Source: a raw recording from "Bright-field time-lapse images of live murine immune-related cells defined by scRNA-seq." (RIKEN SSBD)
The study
The depositors filmed single live mouse cells without labels, then isolated each with an automated cell picker and assigned its type by single-cell RNA sequencing. One set covers three cell lines (T cell, leukemia, hematopoietic progenitor), apparently imaged as a mixture (inferred from the file name); the other covers primary CD4+ T, CD8+ T and B cells from blood.

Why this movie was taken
It is one of many recordings pairing a cell's bright-field appearance over time with its sequencing-defined type. This cell was assigned to the leukemia line. Greyscale transmitted light, Nikon Ti2-E inverted microscope, 20x objective, one focal plane; brightness is optical contrast and depends on focus, not a reporter. 30 frames, 1 min apart, 0 to 29 min. The field is a 32 x 32 µm crop, enlarged 4x to 400 x 400 pixels (0.08 µm per pixel as shown; original 0.32 µm), with fixed contrast and no frames dropped or averaged. The crop appears to be re-centred on the cell in each frame, so travel across the dish cannot be read. No treatment, stimulus or control is recorded; medium, temperature and substrate are unknown.

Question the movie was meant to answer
No specific question is recorded; what do this cell's outline, surface and internal texture look like over 29 min, and do they change?

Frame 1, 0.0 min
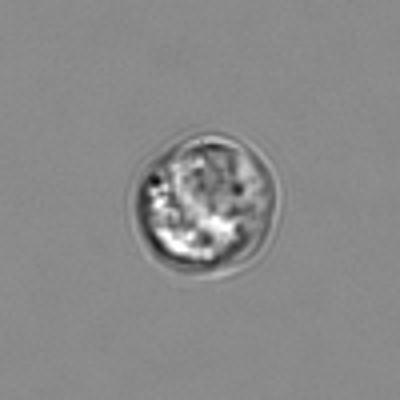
This mouse leukemia-line cell is a blood-lineage cell without a tissue scaffold, so its shape depends on its own cortex, the actin-myosin layer under the plasma membrane. In other leukocytes, cortical tension rounds the cell up when adhesion is weak, while local actin growth or cortical weakening produces protrusions or blebs. The nucleus fills much of such a cell, and mitochondria, vesicles and lipid droplets crowd into the remaining cytoplasm, moved by motors and by the active cortex. The recording tests how stable this arrangement is over 29 minutes without any recorded stimulus, in a cell whose type was later assigned from its RNA.

The cell now appears rounded and intact, about 11–12 µm across, with a continuous edge and no lamellipod or trailing uropod, so it is not polarised for crawling. Its outline bulges gently on one side with a shallow shoulder beside it, suggesting slightly uneven cortical tension or a nucleus pressing outward. The interior is clearly lopsided: a smoother, greyer region beneath the bulge is probably the nucleus, and its small dark spots could be nucleoli or overlying granules. Coarse, strongly refractile material packs the opposite cytoplasm as a crescent, probably organelles and vesicles displaced by that nucleus. Nothing indicates lysis, but one unlabelled frame cannot establish health or cell-cycle stage.

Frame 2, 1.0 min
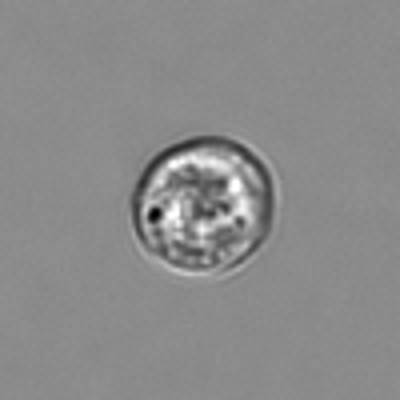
Within a minute the cell has evened out its outline and rearranged its contents, at almost unchanged size (about 11 µm). The bulge and its shoulder are gone, replaced by a smooth arc, while the opposite edge now protrudes slightly between two shallow corners. A contractile cortex could do this by pulling in one weak patch as another yields. In other rounded leukocytes, such shape changes run on actin-myosin contraction within tens of seconds.

The refractile crescent has broken up, and coarse material now also lies beneath the former bulge. Two dark granules on opposite sides, if they are the same ones, both moved about 2.5–3 µm away from that bulge. Spin within the image plane would send them in opposite directions, so the cell probably rolled or its cytoplasm flowed. A focus shift could add to the altered texture and darker rim.

The smooth region no longer stands out, so my nuclear identification, and the idea that a nucleus pushed out the bulge, are now less secure.

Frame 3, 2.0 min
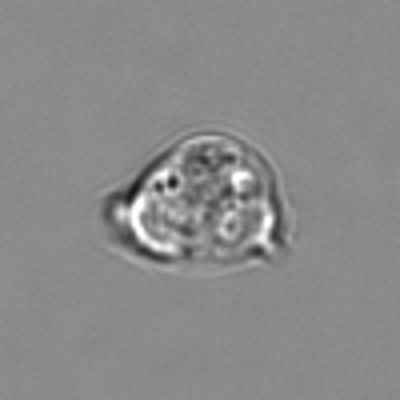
The cell has broken its round symmetry and pushed out two projections within a minute, so its cortex or adhesions have become locally uneven. A broad flange extends about 2 µm from one side and a smaller pointed corner from the other. The face between them has flattened, and the flank above the flange is drawn nearly straight, stretching the cell to about 15 µm across. The smaller corner lies near one of the shallow corners seen at 1 min. Actin-driven protrusion or tension against new adhesions could explain this, and the flange could instead be a bleb; the contrast cannot separate them. Two projections do not yet establish a crawling axis.

A large dark granule now appears as a close pair about 3 µm from its earlier position, perhaps two that overlapped before. A bright inclusion across the cell, if the same one, barely shifted. Internal flow therefore fits this interval better than the whole-cell rolling considered earlier. The ring-shaped body near the pointed corner is probably a vesicle, although a focus change may have revealed it.

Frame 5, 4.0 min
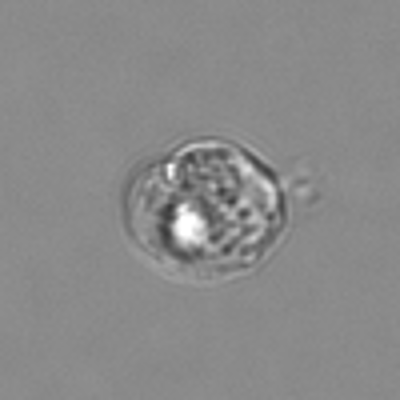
The cell has withdrawn both projections and bulged smoothly where its flange had been, so it is remodelling continually rather than building a stable crawling front. By 3 min the pointed corner was gone, its flank had rounded out, and the flange had narrowed to a small spike. By 4 min the spike has also gone, and a smooth, pale, granule-poor lobe occupies that same side, meeting the dome at a notch. The opposite flank has flattened, and the cell is about 13 µm across. This suits a contractile cortex that stays weak on one side while tightening on the other. The smooth lobe looks bleb-like, though a thin actin-driven sheet remains possible.

A bright body about 3 µm wide now dominates the cytoplasm where only smaller patches lay at 3 min. It could be a vacuole or a bulge acting as a lens. The dark granule pair stayed together until 3 min, but a bright spot now sits near its place, so a height or focus change may contribute. The faint body about 2 µm outside the cell could be a thin process, a shed fragment or debris.

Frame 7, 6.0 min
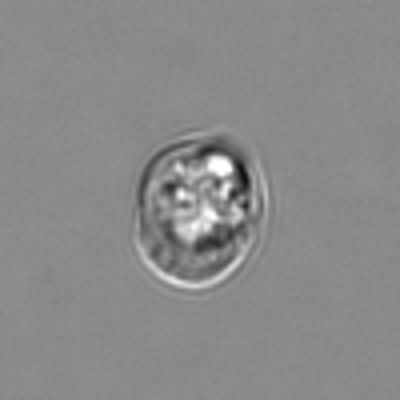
The cell keeps moving its weak cortical sites: one lobe subsides as another forms, without a fixed front. By 5 min the earlier lobe has gone and a pale, granule-poor one about 3 µm wide bulges from the formerly flattened opposite flank. A bright, beaded line marks its base, as if cytoplasm had pushed past the old cortex. That favours a bleb, in which pressure lifts membrane off weakened cortex, over an actin sheet, though actin is unlabelled.

By 6 min only a thin rim remains there, and a smooth cap about 3 µm deep fills a third side. The cell is now about 13 by 11 µm, its long axis turned roughly a quarter. The lobe may travel round the edge, or new ones may form; minute sampling cannot tell.

The bright body lost its form within a minute, making my vacuole reading less likely than a lens effect. A dark granule reappeared where the bright spot lay, supporting a height or focus change. The outside body is no longer visible.

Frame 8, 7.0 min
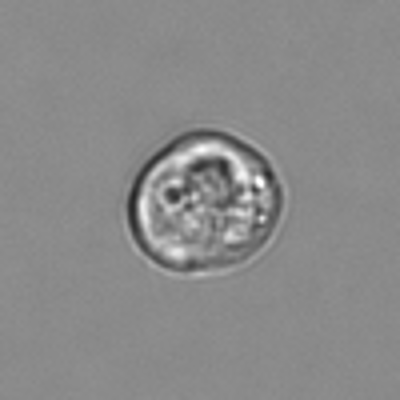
The cell has taken its cap back into a rounder body, so this protrusion, like the earlier ones, lasted only a minute or two and did not become a leading edge. The smooth cap has flattened into a shallow arc with granular material much closer to the membrane, while the cell has widened to about 12 by 11.5 µm. In blebbing cells, actin and myosin reassemble under the lifted membrane and pull it back; that would fit here, but neither is labelled.

The flank that carried only a thin pale rim at 6 min now bulges outward and holds two small bright granules near its edge. Cytoplasm has probably filled that rim as the cap shrank, although rolling could also bring granules there. The dark granule on the opposite side, if the same one, moved only about 0.6 µm, which argues against a large roll.

The large bright patch has gone and a dark arc now borders a finely textured region under a low dome. This might be a nuclear edge, but the darker cell margin suggests that focus or cell height changed too.

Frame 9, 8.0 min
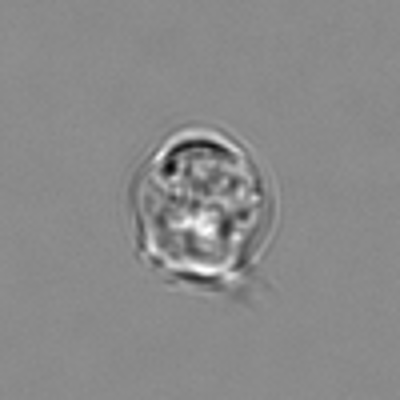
The cell has changed shape again, turning its long axis by about a quarter to become roughly 12.5 by 11 µm, with a smooth dome at one end and a flattened, cornered base at the other. On the flank that bulged at 7 min, the textured cytoplasm has pulled back further than the cell surface. A thin line still runs up to 1 µm outside the granules there and looks like the membrane edge, so it probably encloses a clear, granule-free rim, although a diffraction fringe is possible. Contraction around the flanks, pushing cytoplasm toward the ends, could produce this, as could a tilt of the cell body.

The dome's edge has reversed contrast while the base has not, so the two ends probably lie at different heights. The dark arc now follows the dome's margin, weakening my suggestion of a nuclear edge.

The dark granule, if the same one, moved about 2 µm toward the dome, while small bright granules on the other flank may have shifted the opposite way. That would suit partial rotation better than simple flow, but their identity is uncertain. The faint smear at one basal corner could be a thin process or debris.

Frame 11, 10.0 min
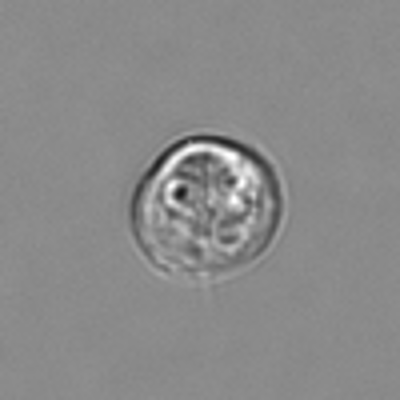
The cell throws out another brief protrusion and then recovers a nearly round shape, showing that its cortex can even out tension within a minute. At 9 min one flank runs nearly straight into a blunt corner, stretching the cell to about 14 µm. By 10 min the corner is gone and the cell is about 12 µm across in both directions. Actomyosin contraction, release of an adhesion or both could explain this recoil.

A short stub projects from the base at 9 min, and a barely visible strand lies at the same place at 10 min, although the outline beside it has changed. The smear at 8 min lay about 3 µm further round, so it may be a different structure or one that slid along the edge. A thin membrane tether or retraction fibre is plausible, but stuck debris remains possible and neither establishes a uropod.

Granules now sit inside a paler peripheral rim, and a ring about 2 µm wide may be a vesicle. Two dark granules are candidates at both 9 and 10 min, so my 8-min single-granule track, and the partial rotation drawn from it, is unreliable. The dome's edge contrast has reversed again, so height or focus still affects the texture.

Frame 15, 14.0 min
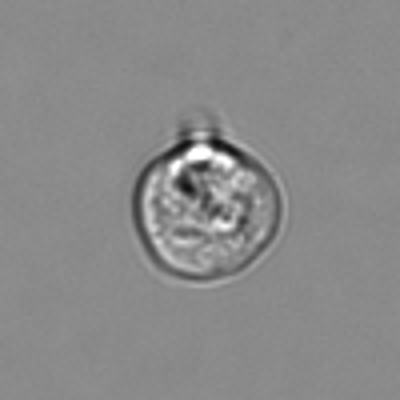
The cell has reactivated its edge: protrusions appear at new sites each minute while the body stays rounded, about 11–12 µm across. At 11 min the base draws to a point near the earlier strand, consistent with a tether or adhesion pulling there. At 12 min the cell makes two at once: a faint flap beside the base, and a broad, low, granule-poor lobe on the far flank, with bright material along its inner side, resembling the 5-min bleb. A blunt bulge occupies the flank beyond the flap at 13 min, and by 14 min a pale, granule-poor knob about 3 µm wide sits on the opposite pole.

The flap, bulge and knob advance in one rotational direction. In some other rounded cells, blebs are thought to circulate this way as membrane detaches from the cortex ahead and is re-anchored behind. The simultaneous lobe on the far flank does not fit a single travelling bleb, so separate weak sites are at least as likely. The main dark granule, if the same one throughout, stays in one sector and ends within 1 µm of its start, arguing against the whole cell simply turning.

The knob's narrow base suggests a bleb pushed through a local cortical gap, probably out of focus. The bright patch beneath it may be a lens effect rather than an organelle.

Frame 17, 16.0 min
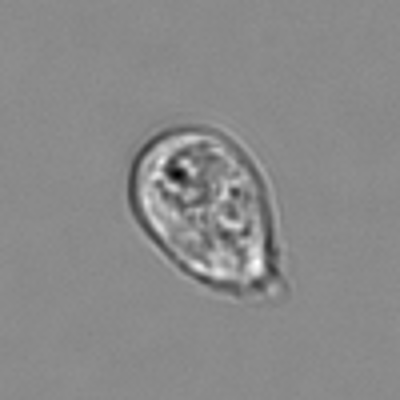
The cell gives up its polar knob and stretches into a teardrop, its clearest front-to-back asymmetry so far. By 15 min the knob has sunk to a low, skewed stub, while a faint veil appears outside the obliquely opposite flank. By 16 min the stub's side is a smooth dome and the veiled side tapers to a corner with a small pale knob about 1.5–2 µm wide. The body is now about 15 by 10 µm, with a similar projected area, so the cell has probably redistributed its volume rather than swollen.

Contraction along the flanks, or a tether or adhesion holding the tip, could draw this shape. It resembles the uropod of a polarised leukocyte, but travel cannot be read and one frame does not show persistence.

The new site lies far from the old knob and appeared while its stub remained, a second sign, after the paired protrusions at 12 min, that one circulating bleb cannot explain these changes. The main dark granule, if the same one, stays in its sector and ends nearer the dome, which fits elongation better than rolling.

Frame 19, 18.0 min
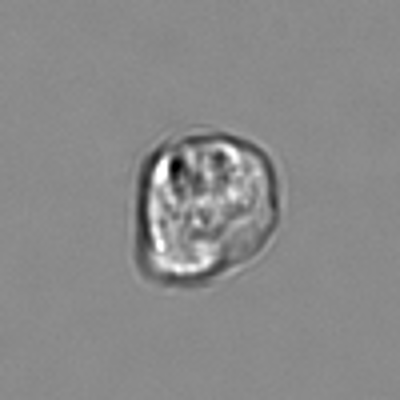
The cell pulls itself out of the teardrop in two steps, losing its tail only after its body has shortened, and then bulges at another site. By 17 min the body has shortened to about 12 µm, yet a pale, knobbly tail still extends about 3 µm from the tapered side. By 18 min no tail is visible, but the cell is not round: one flank is flat and ends in a blunt basal corner about a quarter-turn from the old tail, making the cell about 13.5 by 11.5 µm. Actomyosin contraction or loosened adhesion could drive the recoil, and the corner may mark cortex that yielded or another attachment. The tail was probably drawn back in, since no free fragment appears, but detachment or movement out of focus remains possible. It lasted only two frames, so the uropod comparison at 16 min now looks weaker.

A smooth, granule-poor area about 3 µm deep now fills the former tail side, with a curved line separating it from the granules. As at 5 min, this suits a bleb whose base is marked by old cortex, though a thin cytoplasmic sheet is possible. The main dark granule, if the same, ends within 1 µm of its start, so rolling need not explain the change.

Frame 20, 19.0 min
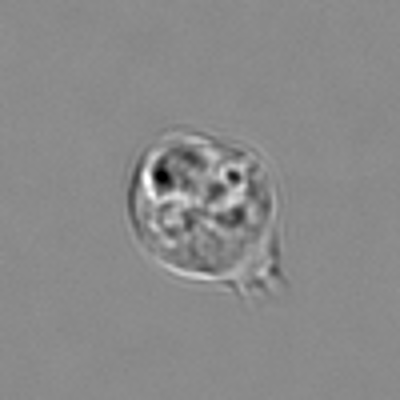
The cell has rounded its body to about 12 µm across while a frilled process reaches about 3 µm beyond it, on the same side as the 16–17 min tail. The flat flank and basal corner seen at 18 min are gone, so the cortex has evened out everywhere except at this site. The process has a broad base and several fine, pointed tips, unlike the smooth lobes seen earlier. Retraction fibres held by adhesions, or thin actin-based spikes, therefore seem more likely than a simple bleb.

Its return on that side weakens my 18-min view that the tail was probably drawn back in. The cell edge has gone from thick and dark to thin and pale, so changed focus or height may have hidden the tail at 18 min. Regrowth is also possible. A repeatedly used attachment site or weak uropod becomes more plausible, but crawling is not shown.

The main dark granule, if the same, moved about 1.4 µm and stays in its sector, again giving no sign of a large roll.

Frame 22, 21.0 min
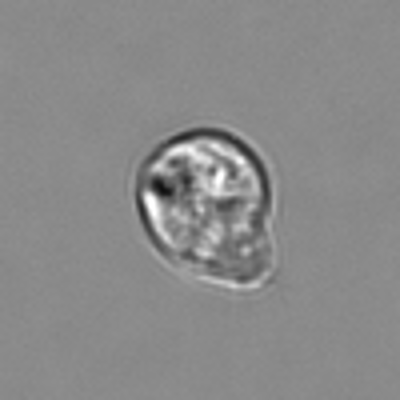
The cell keeps deforming toward the side that carried the frilled process, but now by moving its body into that region instead of holding out fine tips. By 20 min it is an oval about 14–15 by 11 µm, with only a faint rim and a bright streak where the frill stood. By 21 min a broad lobe with a notch on one flank occupies this end, while the opposite end is a smooth dome. The lobe contains textured cytoplasm and small bright granules, unlike the earlier granule-poor, bleb-like bulges. Contraction around the dome could push cytoplasm into a weaker or still attached region, although actin-driven spreading is also possible.

Repeated protrusion here since 16 min strengthens the idea of a persistent weak or adhesive site, but the changing form does not establish a uropod. The lobe's edge is pale where the dome's is dark, so it probably lies at another height, and a focus change could hide remaining fibres. The main dark granule, if the same, shifted under 1 µm, arguing against rolling.

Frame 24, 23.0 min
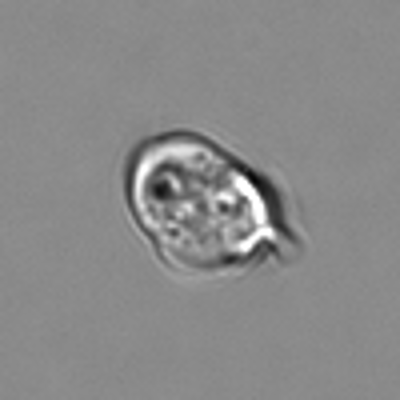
The cell takes back its broad lobe and then draws out a tail from the same end, so this side keeps deforming even when the body rounds up. By 22 min the notch and lobe are gone and the cell is a smooth oval, about 12.5 by 11 µm, with only faint streaks outside the flank. By 23 min the body tapers to a forked process reaching about 2–3 µm beyond it, with dark, straight sides that look pulled taut. Contraction of the body against a held attachment would give this shape; active extension is also possible. The streaks at 22 min suggest fine fibres can persist while nearly invisible, which supports a lasting adhesive site or weak uropod, though crawling still cannot be read.

A shallow, pale bulge beside the tail begins at a small notch and may be a bleb, showing that the cortex still yields elsewhere. The main dark granule, if the same, stays within about 0.5 µm of its place, so the body probably did not roll.

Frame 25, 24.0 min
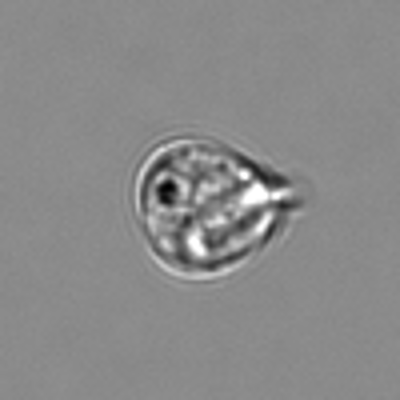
The cell keeps its tail for a second minute but gathers it into a narrower process while the rest of the body rounds up. The two tips of the fork have given way to a single process with a bright core, reaching about 2 µm beyond a teardrop body about 11 µm wide. Flank contraction funnelling cytoplasm toward a held tip could produce this; one branch may also have detached or been absorbed.

The tail's base has shifted about 30° around the body, yet the main dark granule, if the same, moved only about 0.6 µm, less than the roughly 2 µm expected if the whole cell had turned with it. The body may have drifted sideways around an anchored tip, which re-centring would hide, or the tail may have slid along the cortex. A mobile or flexible attachment now fits better than a fixed cortical site.

The notch and suspected bleb have gone, leaving a smooth arc, so that bulge was brief. The rim's reversed contrast suggests changed focus or height, so the new bright patches need not be new organelles.

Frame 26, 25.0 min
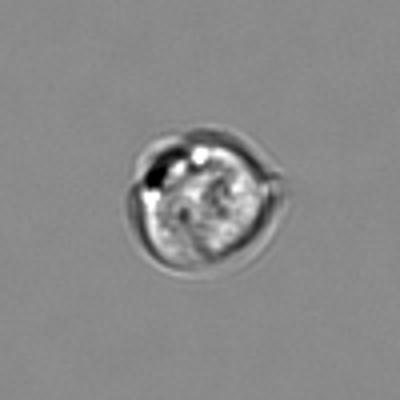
The cell pulls most of its tail back into a rounder body while its cortex changes well away from the tail, about a third of the way around the cell. The body now measures about 12 µm in both directions, and only a small pointed stub, about 1 µm long, remains near the old tail. Its position suggests shortening of the same process rather than a new protrusion. Contraction or partial release of an attachment could do this, though part of the tail may be out of focus.

Obliquely across the cell, two notches bracket a shallow lobe about 5 µm wide, whose edge contrast is the reverse of the neighbouring rim, so it probably lies at another height. A bleb between tighter bands of cortex fits best. Tail contraction could have pushed cytoplasm there, as at the front of some amoeboid cells, but the lobe is not directly opposite the stub and one frame does not show a stable axis.

The black crescent under the lobe may be its lens effect, the main granule, or both, so that granule can no longer be tracked securely. A smaller dark spot nearby, if the same, shifted only about 0.5 µm, giving no sign of a large roll.

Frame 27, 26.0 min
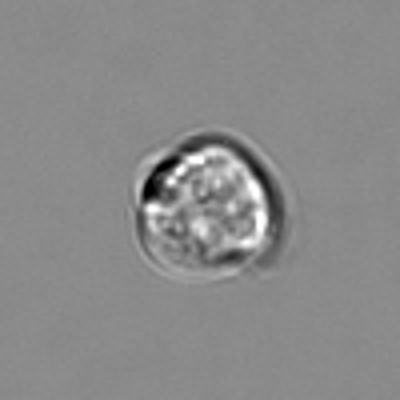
The cell no longer shows its pointed tail and is smoothing the lobe that lay obliquely across from it, keeping a rounded body about 12 µm across. The tail has been drawn in or has gone out of focus. The upper notch beside the lobe is shallower and its rim sits closer to the body, as expected if cortex is reassembling beneath a bleb and drawing it in, though actin is unlabelled. The lobe sank as the stub vanished, so this interval does not support my 25-min idea that tail contraction was feeding it. The black crescent stays just as dark while the lobe flattens, and its blackest part lies in the main granule's sector, less than 1.5 µm from where that granule was last tracked. A pure lens effect should fade with the lobe, so a real inclusion near the edge is now at least as likely.

A smooth rim, widened to nearly 2 µm, now covers the former tail flank and ends in a faint, blunt flap roughly 60° around from the old stub. The cell may have spread a thin sheet or shallow bleb there, or folded the tail along its side. The rim is dark on this flank but pale at the neighbouring base, so unequal height could exaggerate its width.

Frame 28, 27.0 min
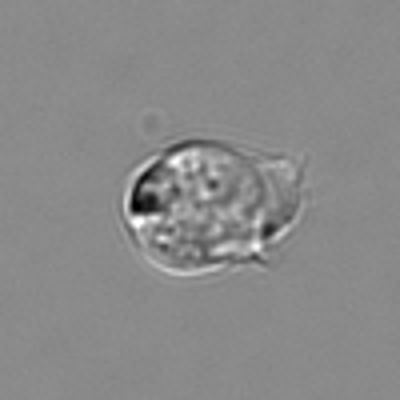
The cell spreads a broad, thin extension over the former tail flank, lengthening to about 14.5 by 11 µm while its granular body stays rounded. The extension reaches about 3 µm beyond a curved line that marks the body's edge. It is nearly granule-free, as a bleb would be, but its pointed corner and straight margin look taut, favouring an actin-supported sheet or membrane stretched between attachments. The widened rim at 26 min may have been its beginning.

A sharp spur about 1 µm long now stands where the blunt flap lay, so that structure probably persisted as an anchored fibre. Fine attachments may therefore have been present but out of focus at 26 min. Renewed deformation here supports a long-lived adhesive region or weak uropod, though crawling remains unreadable.

The lobe on the other side has nearly merged into a smooth end, but a slight kink and a change in rim contrast still mark one of its borders, so that cortex may not have fully recovered. The black crescent persists there although the lobe is almost flush, which strengthens the reading of a real inclusion over a lens effect.

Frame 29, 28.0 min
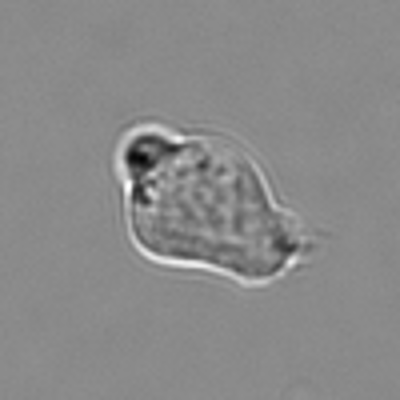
The cell now stretches between two contrasting ends, about 17 by 11 µm, its clearest polarity since the teardrop at 16 min. At one end a rounded knob about 4 µm wide pinches out between two notches, as a bleb does when pressure pushes membrane through a gap in tighter cortex. At the other, the thin extension has given way to a textured, blunt lobe, with fine, roughly parallel strands reaching about 2 µm beyond it. They look like retraction fibres, strengthening the case for an adhesive, uropod-like rear. Contraction of a held rear could drive fluid into the knob, reviving my 25-min idea, but one frame cannot prove the coupling and travel is hidden.

The knob rises near the lobe that had smoothed by 27 min, so that cortex probably remained weak. Dark material now lies inside it and at its neck: an inclusion may have entered, or the curved knob may act as a lens. The uniformly pale rim suggests focus or height changed too.

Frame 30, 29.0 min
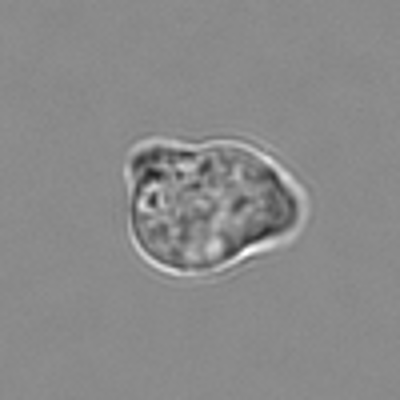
The cell shortens from about 17 to 14.5 µm and loses both extremes of its shape, so the strong polarity at 28 min lasted a single frame. The knob has sunk into a low shoulder about 5 µm wide, with a curved dark line beneath it continuing the body's edge. This suits a bleb being drawn in over old cortex. Its blackest material has faded or regrouped at that base, favouring a lens effect, although an inclusion could have moved back.

The opposite lobe is now a smooth, tapered tip about 30° around from its former position, with no visible strands. Release of attachments and contraction could explain the recoil, but the tip's broad, pale edge suggests a height change that may hide fibres. The shoulder and a nearby dark granule barely moved, so the whole cell did not simply turn.

Over 29 minutes the cell stayed intact without dividing, repeatedly reshaping its surface. Recurrent deformation on one side supports a favoured adhesive region, but neither a stable uropod nor crawling is established.

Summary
This leukemia-line cell behaves as a pressurised body inside a contractile cortex. Uneven tension, adhesion or actin growth probably deforms it, and contraction probably rounds it up again; none of these was labelled.

It began nearly round, about 11–12 µm across, with a lopsided interior. From 2 to 14 min it made short-lived projections and smooth, granule-poor lobes at changing sites, sometimes two at once, as at 2 and 12 min. The lobe with a beaded base at 5 min and the narrow-necked knob at 14 min looked most like blebs. Most lasted a minute or two; in other cells, blebs expand in about 10–30 s and are pulled back over 1–2 min (PMC4632591). Between them it regained a round outline, as at 10 min.

From 16 min, deformation returned mostly to one side: a teardrop, a frilled process at 19 min, a taut forked tail at 23 min gathered into one process by 24 min, then a thin extension at 27 min. A blunt corner elsewhere at 18 min was the clearest exception. At 28 min the cell stretched to about 17 µm, with fine strands at this end and a knob opposite. By 29 min it had shortened to about 14.5 µm. It stayed intact and did not divide.

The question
The movie answers the question partly. The outline clearly changes, often within a minute: compare the round cell at 0 min, the cornered body with a smooth peripheral area at 18 min, the tailed teardrop at 24 min and the tapered, shouldered cell at 29 min. Its surface alternates between smooth arcs, bleb-like lobes, pointed processes and fine strands.

The interior is granular throughout and its pattern changes, from the packed crescent at 0 min to scattered texture at 7 and 29 min. How much is organelle movement remains unclear, because reversing rim contrast points to changes in focus or height. Crawling cannot be judged in a re-centred crop. One cell cannot show what typifies leukemia cells: in the same dataset, another cell of this line made tails and lobes on several sides, while a third stayed nearly round until about 27 min.

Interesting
The cell shifts from roving lobes to repeated deformation on one side. From 16 min the largest protrusion fell within one 75° sector in 13 of 14 frames. Smaller or isolated protrusions had already used that side at 2, 9 and 13 min, so the preference may have strengthened rather than begun. This could mark spontaneous polarisation or an adhesion. I am fairly sure of the pattern, not its cause. Uncropped tracking, with F-actin and myosin labels on adhesive and non-adhesive substrates, would test it.

The tail at 23–24 min and the strands at 28 min look like membrane held by attachments, since the body tapers toward them with taut sides. My confidence is moderate. Interference reflection or TIRF imaging of a membrane dye could reveal contacts, and blocking integrins should remove them if integrins hold them.

From 16 min on, the darkest internal body stays in one sector, roughly opposite the favoured side, in every frame, and a similar body lies there at 10–13 min. So the cell probably did not spin while its surface changed, and the protrusions share an axis with its contents. The body might be a lipid droplet or vacuole held by internal organisation, or several bodies seen at different heights, and from 25 min a lens effect may add to it. I am moderately confident of its position, but not of its identity. Lipid and lysosome dyes with z-stacks every few seconds would settle its identity and motion.

